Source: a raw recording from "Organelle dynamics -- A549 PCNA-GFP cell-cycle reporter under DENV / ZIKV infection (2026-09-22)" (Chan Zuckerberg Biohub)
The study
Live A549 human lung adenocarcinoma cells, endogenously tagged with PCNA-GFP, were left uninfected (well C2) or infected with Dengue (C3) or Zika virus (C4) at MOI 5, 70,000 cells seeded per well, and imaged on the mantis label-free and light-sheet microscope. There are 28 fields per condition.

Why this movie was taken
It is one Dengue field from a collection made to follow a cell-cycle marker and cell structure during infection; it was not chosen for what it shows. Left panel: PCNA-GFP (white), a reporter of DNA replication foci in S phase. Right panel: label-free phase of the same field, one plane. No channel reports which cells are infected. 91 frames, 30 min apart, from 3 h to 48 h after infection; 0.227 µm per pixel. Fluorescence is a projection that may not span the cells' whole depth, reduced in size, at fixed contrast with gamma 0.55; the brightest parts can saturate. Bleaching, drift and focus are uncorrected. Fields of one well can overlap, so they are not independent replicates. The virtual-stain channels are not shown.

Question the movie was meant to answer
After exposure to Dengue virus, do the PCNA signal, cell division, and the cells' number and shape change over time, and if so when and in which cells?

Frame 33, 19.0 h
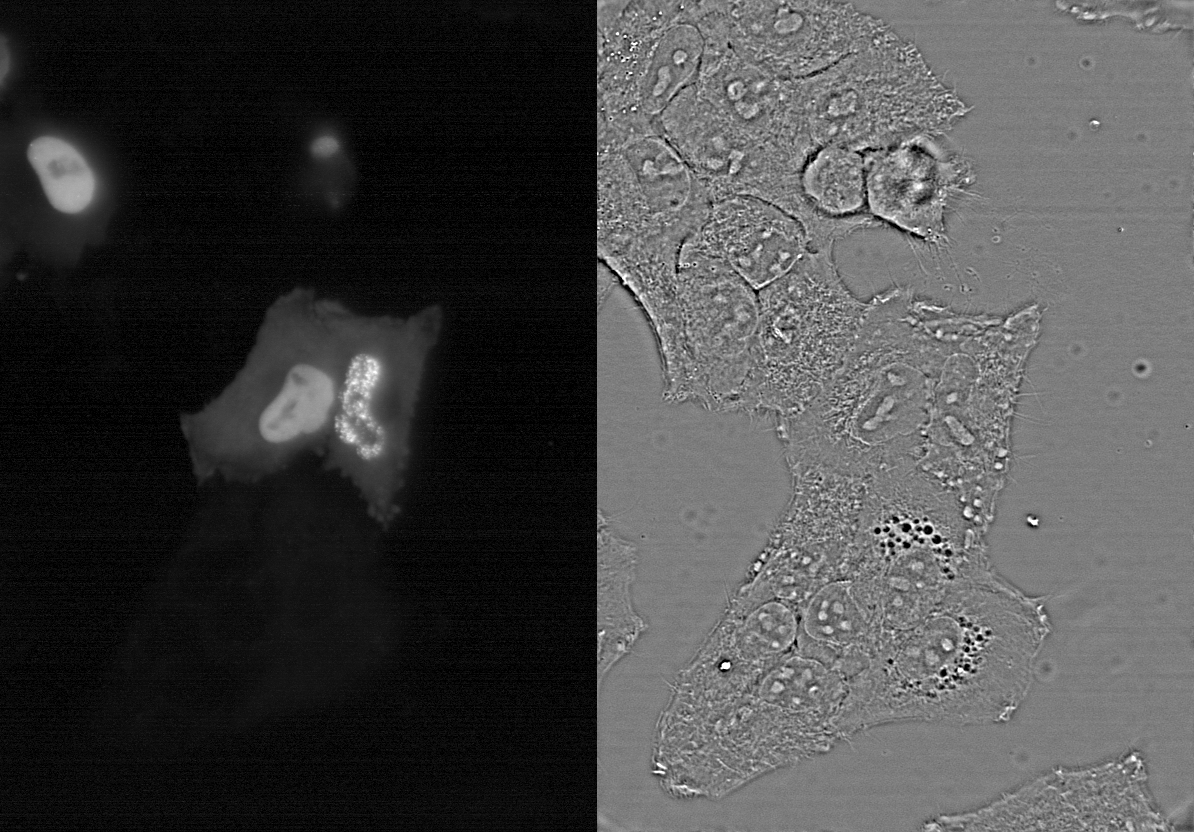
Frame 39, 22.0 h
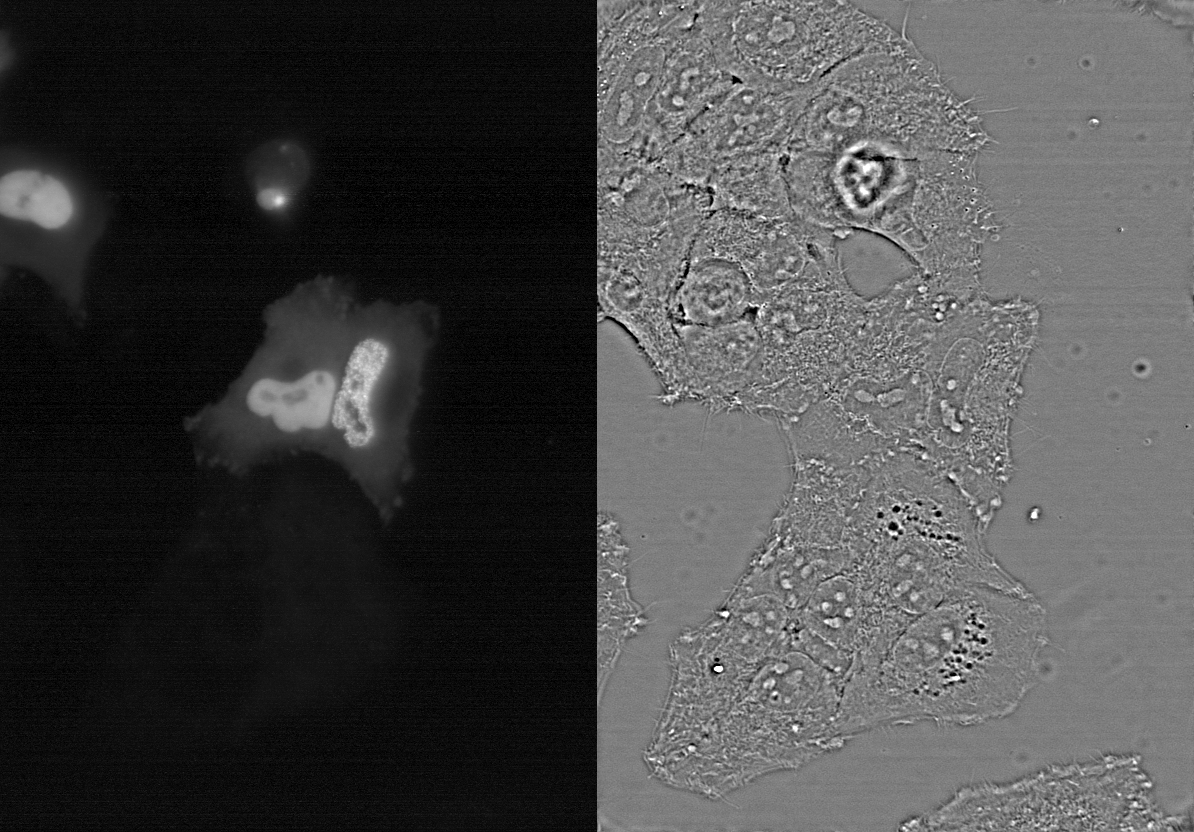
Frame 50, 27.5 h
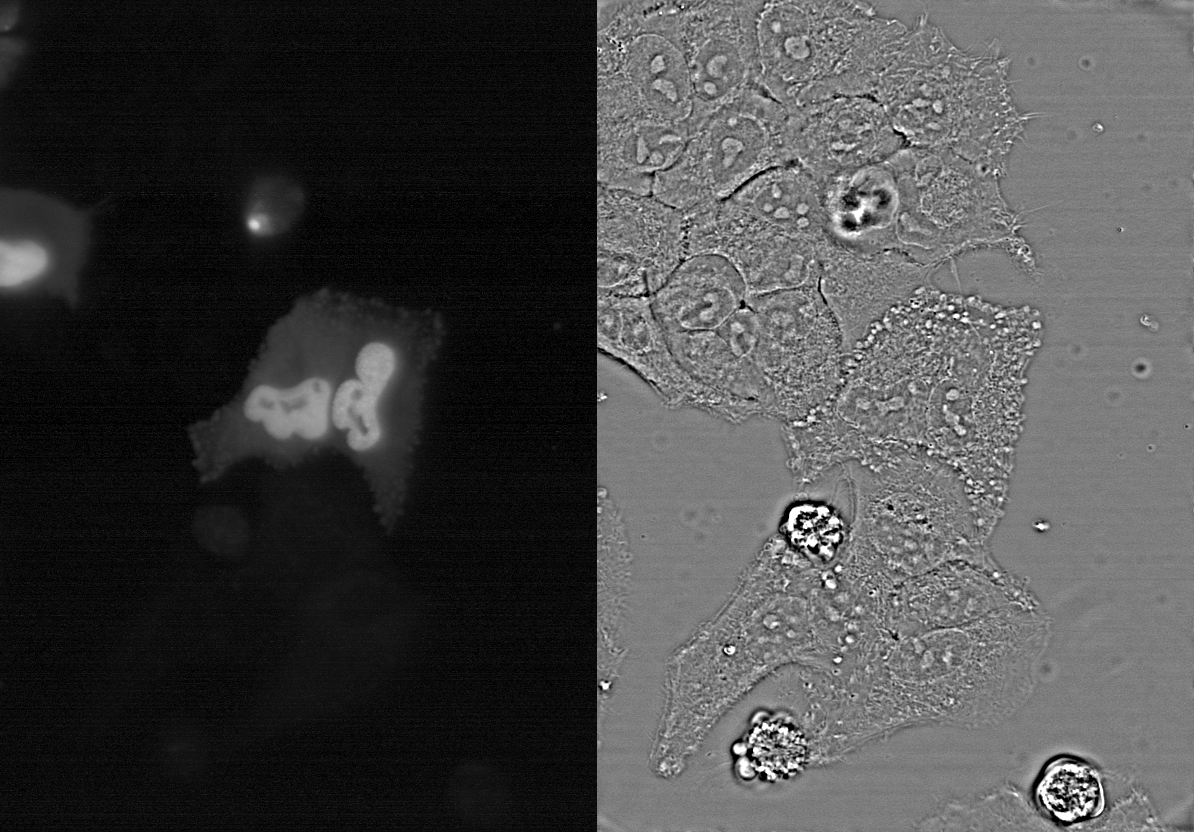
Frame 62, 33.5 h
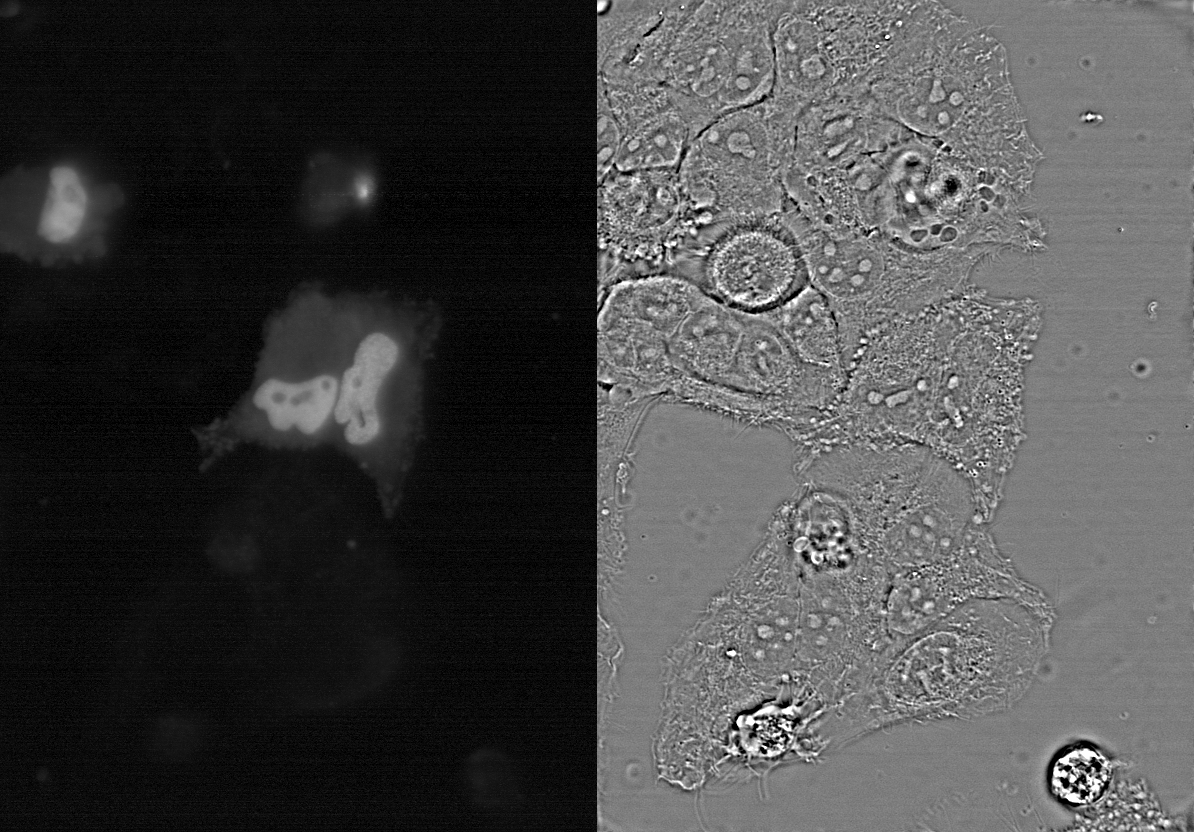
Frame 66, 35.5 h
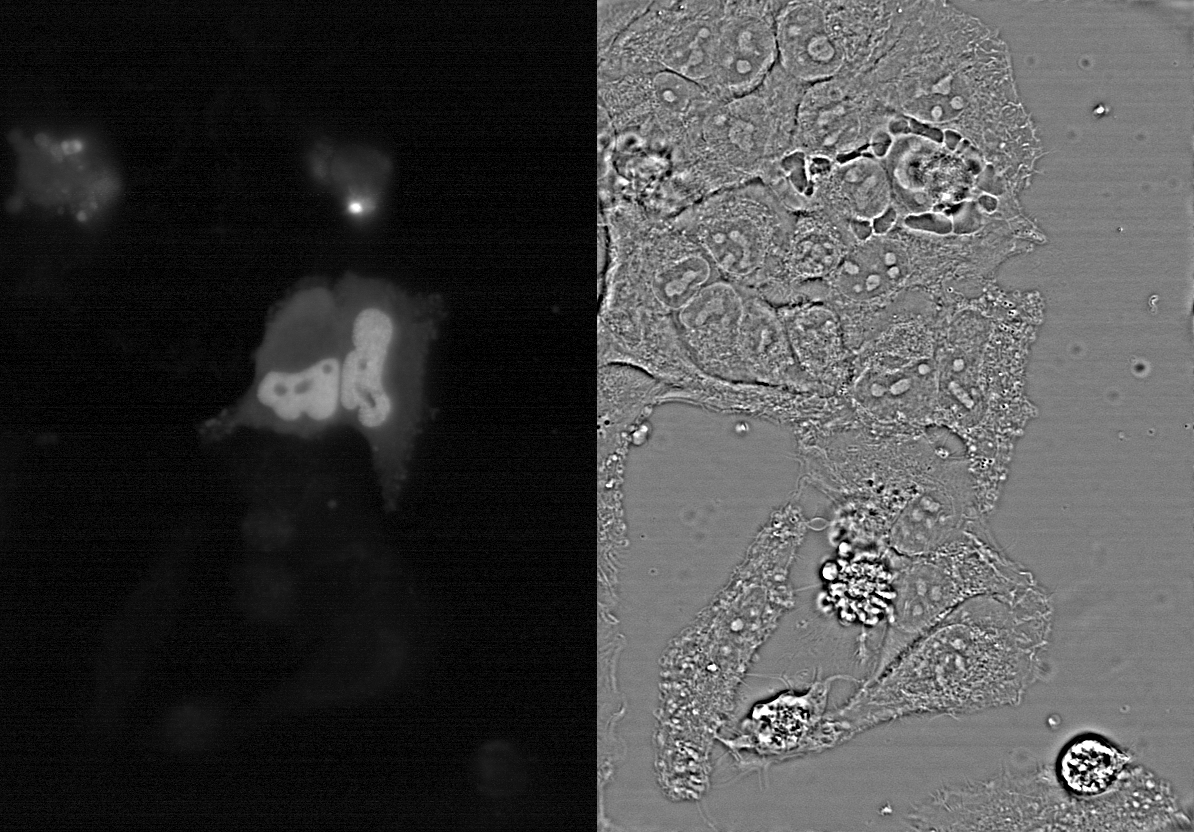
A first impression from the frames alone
S phase is entered early after birth, loses its PCNA foci after about 6 h with no late pattern, then holds a fine static grain for a further 24 h. Seen: bright foci from 18-18.5 h become finer and denser, lose contrast between 23.5 and 24.5 h, and never pass through rim or large-cluster patterns. A faint grain that the smooth sister lacks lasts to 48 h. The upper tagged cell in the same field ran the full sequence in about 15 h. Inference: G1 was short (about 5 h), then replication was aborted or nearly frozen in a living cell, with some PCNA still held on chromatin. Candidates are replication stress from under-licensed or damaged DNA inherited at a faulty mitosis, a checkpoint halt, or an infection-linked loss of nucleotides or S-phase factors.

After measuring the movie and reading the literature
DNA copying stops early in dengue-exposed nuclei
In one dengue-exposed lung cell the bright spots that mark DNA copying vanished about six hours after they appeared, without the usual later stages, and the cell lived on for a day; up to three more nuclei in two other dengue fields did something similar and none did in three uninfected fields, but the numbers are too small to blame the virus.

What cannot be tested comes first: no channel shows infection, DNA content or DNA synthesis, and the fluorescence is one projection. Loss of PCNA foci is seen; stopped replication and its cause are inferred.

A cell copying its DNA gathers PCNA into foci in a set order: fine spots, nuclear rim, then large clusters that dissolve abruptly. In the main field one daughter nucleus breaks this order. The mother divides at 12.5-13 h without visible fault. Only the outer daughter fills with foci, at 18-18.5 h. Between 23.5 and 24.0 h granularity drops from 0.070 to 0.038, while the touching sister barely changes. No rim or cluster stage appears. Two complete S phases took 14-14.5 h and ended at 0.18-0.20. Defocus or saturation does not readily explain a loss confined to one nucleus for 24 h, though foci outside the projected depth cannot be fully excluded.

Two parts of the first reading weaken. The later grain is real in amount (0.030-0.034 against 0.022-0.023; 46 of 46 frames, one pair) but not shown to be static: positions correlate no better than the sister's. It may be bound PCNA or chromatin texture. G1 is not clearly short. Nuclear growth, 1.2x in area and about 1.45x in PCNA, overlaps a complete S in the same field, so size does not prove that copying was incomplete.

Similar events occur in two other Dengue fields. In C3_0049 one nucleus loses its foci after about an hour and lives, another loses them and dies at 21.5 h, and a third goes dark for about 2 h and resumes. A fourth, in C3_0130, fades at about 15 h amid blur. Of S entries watched from the start, 4 of 10 in Dengue fields lost foci for good within about 6 h, one doubtful; 5 kept them and 1 regained them. In three uninfected fields 0 of 12 lost them in that time. One-sided Fisher, computed by hand, gives p = 0.03, but 0.06 without the main field and 0.15 without the blurred case too. A wider count (p = 0.006) is biased by S phases begun before filming. The contrast was noticed first and counted after, by eye, in one well per condition. A link to the virus is therefore open.

The nearest known result is low-dose hydroxyurea removing mid and late PCNA patterns in HeLa cells, which still finish S (PMC3447815). Dengue is known to lower cell-cycle proteins including CDK2 in A549 (PMC3966871). What is left as new is abrupt, once reversible, early focus loss in dengue-exposed cells. Blind scoring of all 84 fields, then EdU, DNA content and viral antigen in tracked cells, would decide.

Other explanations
1. Focus or depth artefact: about 7%. For: one projection that may miss depth; blurred frames in C3_0130; edge sharpness dips slightly in both sisters. Against: sister texture unchanged; defocus would have to last 24 h in one nucleus only.

2. Fast but normal S, late stage missed between frames: about 10%. For: PCNA content and area gains are within the range of a complete S. Against: control late clusters last several frames in the clear strips; residual grain.

3. Replication continues at low focus density, hydroxyurea-like: about 25%, overlapping the best explanation. For: 24 h of residual grain; precedent in PMC3447815. Against: grain level flat, no late stage, no further growth after about 26 h.

4. The grain is chromatin texture or uneven thickness, not bound PCNA: about 50% for the grain alone. For: fixed positions not shown; folded nucleus. Against: the lobed sister and the same nucleus in G1 are smoother.

5. Faulty mitosis or inherited damage: about 15%. For: only one sister enters S; lobed nuclei. Against: two-way division with no visible bridge or fragment at 30 min sampling; lobed control nuclei complete S. Damage is invisible here.

6. Light damage or chance cell-to-cell variation: about 20%. For: small counts; p = 0.06-0.15 without the main field. Against: same exposure schedule in C2 with 0 of 12.

7. Well effect other than virus (density, stress from dying neighbours): cannot be separated, one well per condition.

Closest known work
NEAREST: PMC3447815 (opened): endogenous PCNA imaged live in HeLa; low-dose hydroxyurea abolishes mid and late PCNA patterns, more than doubles S phase, and cells eventually complete it and divide. Same: early foci without mid/late pattern. Differs: drug; foci persist; here they vanish after about 6 h in a dengue-exposed A549 nucleus. Left as new: only the setting and the abrupt, once reversible, loss.

PMC5464964 (opened): endogenous PCNA reporter; granularity peaks at the end of S. Same kind of measure; no aborted S in the passages read.

PMC11876327 (opened): A549 with mRuby-PCNA and CDK2 sensor; p21-dependent quiescence after replication stress, in G1 after mitosis, rarely G2; not focus loss inside S.

PMC7349641 (opened): review of p21-PCNA; candidate mechanism, but p21 is normally kept low in S.

PMC3966871 (opened): DENV-2 in A549 lowers cell-cycle proteins including CDK2 and cyclin B1; no live S-phase data in the passages read; notes dengue did not affect the cycle in two other cell types.

PMC9093132, PMC5133962 (abstracts only): Zika, DNA damage and p53 in neural progenitors; no PCNA kinetics in the abstracts.

PMC7619400 (abstract only): without the replication checkpoint PCNA/RFC are depleted and S does not finish.

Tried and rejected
- Defocus at the collapse: tested with the touching sister; cannot account for it.
- 'Static' grain: tested, no support.
- Nuclear growth as proof of incomplete S: withdrawn; the complete-S cell in the same field overlaps.
- Short G1: not shown; one control compared.
- First segmentation merged the sisters; redone. Late masks cut off a lobe; late areas and totals not used.
- Tracker breaks in late S and gives false short runs; those in C2 that looked short were inspected and were broken tracks or nuclei leaving view.
- Larger comparison (4 of 11 S-phase ends v 0 of about 25; p = 0.006) is demoted: it mixes in S phases begun before filming, which cannot lose foci early, and so flatters the contrast. The entry-based count replaces it.
- C3_0049 nucleus 1 tracking failed; judged by eye and two automatic frames. Nucleus 2's mask varies in size.
- A second C3_0130 nucleus dims after about 17.5 h; unclear, not counted. Zika not opened; no blind scoring.

